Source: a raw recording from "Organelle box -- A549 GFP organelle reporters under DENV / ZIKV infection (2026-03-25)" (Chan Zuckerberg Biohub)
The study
Live human A549 lung adenocarcinoma cells, each well carrying one GFP-tagged organelle marker, were imaged every 6 h on a spinning-disk confocal in two uninfected wells, a Dengue-virus well and a Zika-virus well. The collection allows a marker and cell morphology to be compared across these conditions.

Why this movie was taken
It is one field of an uninfected control well (A5), one of 17 uninfected fields with this marker; there are 9 Dengue and 9 Zika fields. It was not chosen for what it shows. Left panel: GFP-tagged G3BP1, listed as a stress-granule marker, as a maximum projection that may not span the cells' whole depth; reduced in size, gamma 0.7, contrast fixed across the movies, brightest parts may saturate. Right panel: label-free phase of the same field, one plane, reconstructed from brightfield. Scale 0.353 µm per pixel. Only 4 frames, at 0, 6, 12 and 18 h after the first; cells can move, divide or detach unseen between them. No virus was added to this well. Bleaching, drift and focus are not corrected. Predicted nucleus and membrane channels are not shown.

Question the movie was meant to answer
Without virus, how is the G3BP1 signal distributed in the cells, and do it, cell number, shape or position change over 18 h?

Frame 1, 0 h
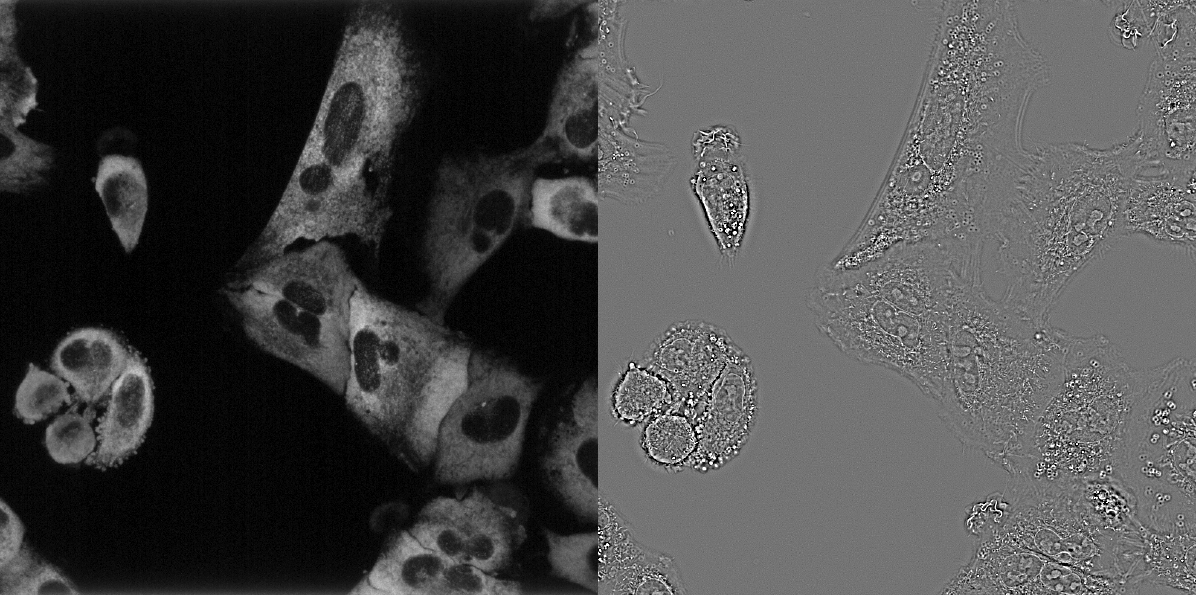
These A549 lung epithelial cells appear to be at rest as far as the stress-granule pathway is concerned: G3BP1 is spread through the cytoplasm rather than gathered into granules. G3BP1 is an RNA-binding protein. From other work, when stress blocks translation initiation, mRNA released from polysomes binds G3BP1 and promotes its condensation into granules [PMC10824102], which dissolve on recovery. Flaviviruses are reported to interfere with this response [PMC6613768], so this uninfected well supplies the baseline.

Here G3BP1 fills the spread cells with a finely mottled haze and is largely excluded from their nuclei. The few specks, about 1 µm across, are too sparse to indicate a stress-granule response. Marker level differs between neighbours, probably through expression and cell thickness.

The cells themselves are less uniform. Several spread cells have lobed nuclei, or two or more nuclear profiles of unequal size, some with nucleolus-like bodies in phase, suggesting earlier failed or faulty divisions. Most adhere flat in a loose sheet. A compact cluster of four has a beaded margin; its two smaller, rounder members have only faint nuclear voids, as freshly divided daughters might, though poor attachment or injury could look similar. A lone tapered cell abuts a wrinkled, G3BP1-poor body. A similar body lies beside another cell, so this is probably adherent cell remnant rather than its protrusion.

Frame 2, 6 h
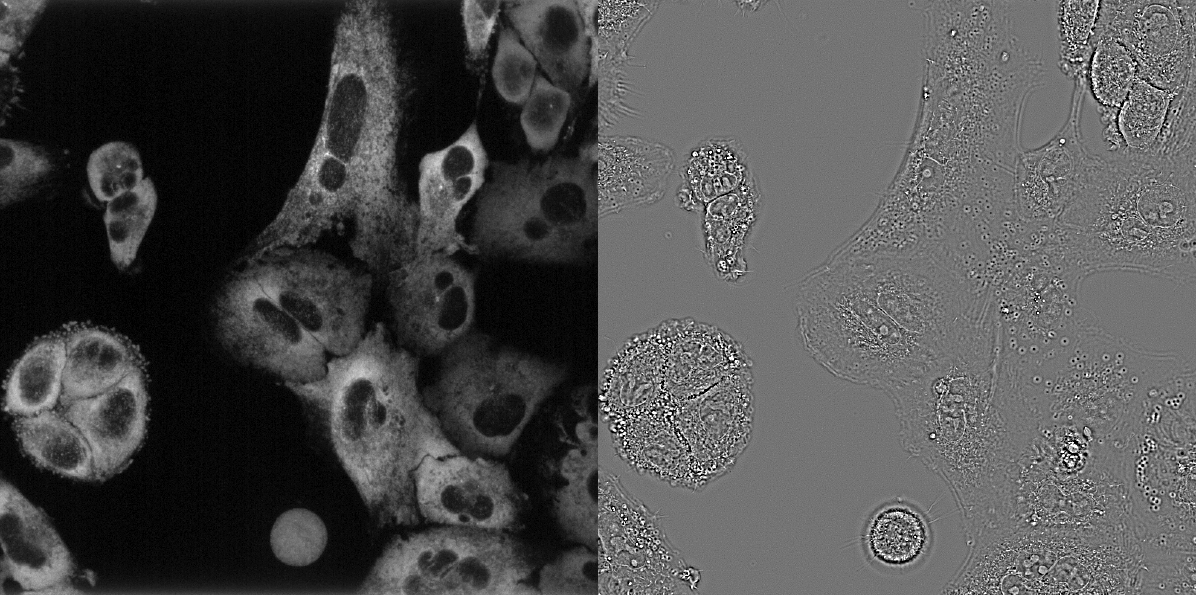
The cells keep growing and rearranging without turning on a visible stress-granule response: G3BP1 still fills their cytoplasm and spares interphase nuclei, with only isolated specks about 1 µm across. Small G3BP1-free holes pit several spread cells, probably where vesicles or droplets exclude the protein.

A newly seen spherical cell, about 20 µm across, has G3BP1 throughout and no nuclear void. Fine fibres radiate from its edge in phase, like the retraction fibres that tether rounded mitotic cells in other work [PMC7614879], so it is probably mitotic, its nuclear envelope broken down and G3BP1 free to mix. Elsewhere two small, matched, compact cells with faint nuclear voids sit end to end where cells have filled in the sheet, probably new daughters.

The compact cluster now holds four similar cells with clearer nuclei, so its two smaller round members at 0 h were probably fresh daughters too; its tight packing looks like cohesion rather than death. The lone tapered cell has become a two-bodied pair, through division or an unseen arrival. A clear seam parts the two, and each already shows at least two nuclear profiles, so if they are sisters the division was probably faulty.

The spread sheet has shifted and changed shape, consistent with migration. A boundary now runs between one pair of nuclei, so that apparent binucleate cell is more likely two neighbours; unequal nuclear profiles persist elsewhere.

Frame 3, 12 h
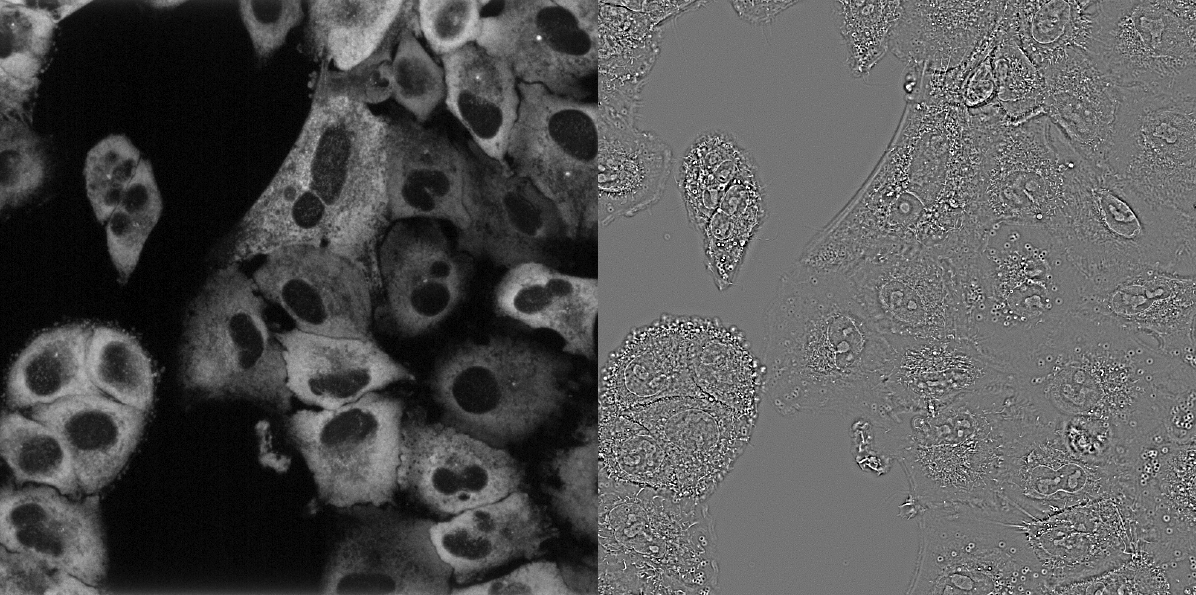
The cells crowd closer into a sheet, and still without stress granules: G3BP1 stays dispersed in cytoplasm. Several cells carry one or two bright specks, too few for the many granules expected in a stressed cell. In a cell with one large and one small nuclear profile, and in the upper cell of the tapered pair, a single speck of about 1 µm lies beside the nuclei as at 6 h. A body fixed in number and place is unlike a scattered stress response and may be a centrosomal or aggregate-like deposit, which this marker cannot identify.

More cell bodies occupy the formerly open space beside the large elongated cell, whose long extension has shortened, probably through a mix of migration and division. The paired cells that lay nucleus to nucleus now sit apart, supporting two neighbours. By contrast, the elongated cell keeps its large nucleus and smaller satellite nuclear bodies, so that asymmetry looks stable rather than a passing stage.

The spherical cell is gone. It may have divided and flattened into the sheet, or detached; no daughters can be traced. A ragged G3BP1-bearing fragment near the sheet edge could be shed or dead-cell material, its source unknown.

The four-cell cluster stays cohesive and spreads, with clear nuclei, which argues further against death, although its margin remains beaded. The tapered pair fits more closely together, but a seam with notches at both ends still separates its bodies, so they have packed together rather than fused, each keeping several nuclear profiles.

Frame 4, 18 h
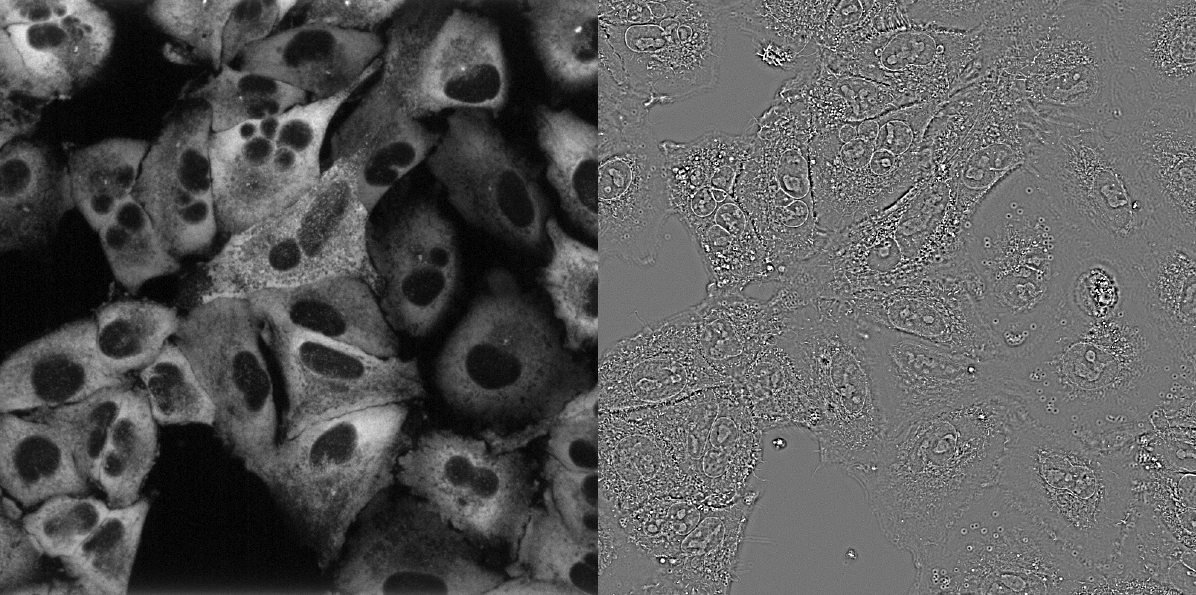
The cells close much of the gap by spreading and joining neighbours, still without a stress-granule response; they now cover roughly two-thirds of the field. G3BP1 remains cytoplasmic. The few specks, including several close together in a newly visible cell with about five nuclear profiles, are too sparse to indicate one, though not unusually small. Single specks seen beside the nuclei of two cells at 6 and 12 h are still there. Crowding and irregular nuclei therefore occur here without visible granule assembly.

The tapered pair broadens and joins the sheet, its two bodies still notched apart and each still with two or more nuclear profiles, so that condition has lasted at least 12 h. The formerly compact cluster flattens, meets the sheet and contains more cells around it, through division, arrival or both. This fits strengthening adhesion and migration, and makes death of the cluster unlikely.

The elongated cell has drawn in, probably as its long edge retracted. Its large and medium nuclei persist, but the smallest satellite can no longer be made out, either lost or masked by thicker cytoplasm. The large nucleus now shows G3BP1 at about 0.4 of the level just outside it, up from about a quarter, while the medium nucleus stays near 0.2. The added signal is mottled like the cytoplasm, so overlying cytoplasm is the likelier explanation than entry into the nucleus. The many-nucleus cell may reflect faulty mitosis, but its origin was not seen.

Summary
G3BP1 is a cytoplasmic RNA-binding protein. In other work, it condenses with mRNA into stress granules when translation initiation stalls. In these uninfected A549 cells it stayed in the dispersed state at 0, 6, 12 and 18 h, filling the cytoplasm and largely sparing interphase nuclei, while the population reorganised around it.

At 0 h the cells formed a loose sheet beside a compact cluster and a lone tapered cell. At 6 h the cluster held four cells with clear nuclei, the tapered cell had become a pair, a compact pair looked like new daughters, and a spherical cell, probably mitotic, had G3BP1 throughout. By 12 h that sphere was gone and more cells crowded beside the elongated cell. By 18 h the cluster had flattened, the pair had joined the sheet and the elongated cell had shortened, closing much of the open space. Division, migration and stronger adhesion together probably explain this, but 6 h gaps hide the individual events. Several cells had lobed or multiple nuclei, without visible granule assembly.

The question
Without virus, G3BP1 is diffuse to finely mottled in the cytoplasm and largely excluded from interphase nuclei, at levels that differ between neighbours. All four frames show this. Isolated specks about 1 µm across appear in every frame, and their number rises as cells cover more of the field, but no cell fills with granules. Some cells in one Dengue and one Zika field shown at the same contrast do fill with many bright specks, so the marker and resolution could have revealed a response here; sparseness, not size, sets these control specks apart. Visible cells increase from about 24 to about 37 by hand count, including those cut by the field edge, and their footprint grows from about one-third to two-thirds of the field as they spread, shift and join neighbours.

The movie answers clearly for distribution at these times, and partly for number and movement: cells cross the field edge, and births, arrivals and losses cannot be separated. Brief granule episodes could be missed, and uncorrected bleaching and focus prevent firm claims about G3BP1 amount.

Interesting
1. The elongated cell's large nucleus looks less empty of G3BP1 than its smaller companion, most clearly at 18 h, when its level relative to nearby cytoplasm rises from about a quarter to 0.4 as the cell draws in; the companion stays near 0.2. Cytoplasm above a flat nucleus in the projection could explain this, or G3BP1 may enter through a leaky envelope. Confidence in the difference is high, in leakage low. Optical sections with lamin staining and a nuclear-import reporter would test it.

2. Cells with several unequal nuclear profiles persist, including both members of the tapered pair from 6 to 18 h and one cell at 18 h with about five. They may arise from chromosome missegregation or failed cytokinesis and survive for hours. Confidence is high for the profiles, moderate for separate nuclei and low for origin. Histone and membrane markers imaged every few minutes would show it; unlabelled parental cells would test whether the tag contributes.

3. The compact cluster keeps a beaded margin through 12 h, then flattens as it meets the sheet. Contact or growing adhesion may trigger spreading. Confidence is high for the change, low for its cause. Faster imaging of isolated and contacting clusters, with E-cadherin or integrin blockade, would separate these.

4. A single speck beside the nuclei recurs in two followed cells at 6, 12 and 18 h. It may mark a centrosomal site or a tag aggregate. Confidence is moderate for persistence, low for identity. A centrosome marker, and a second stress-granule protein, would test it.

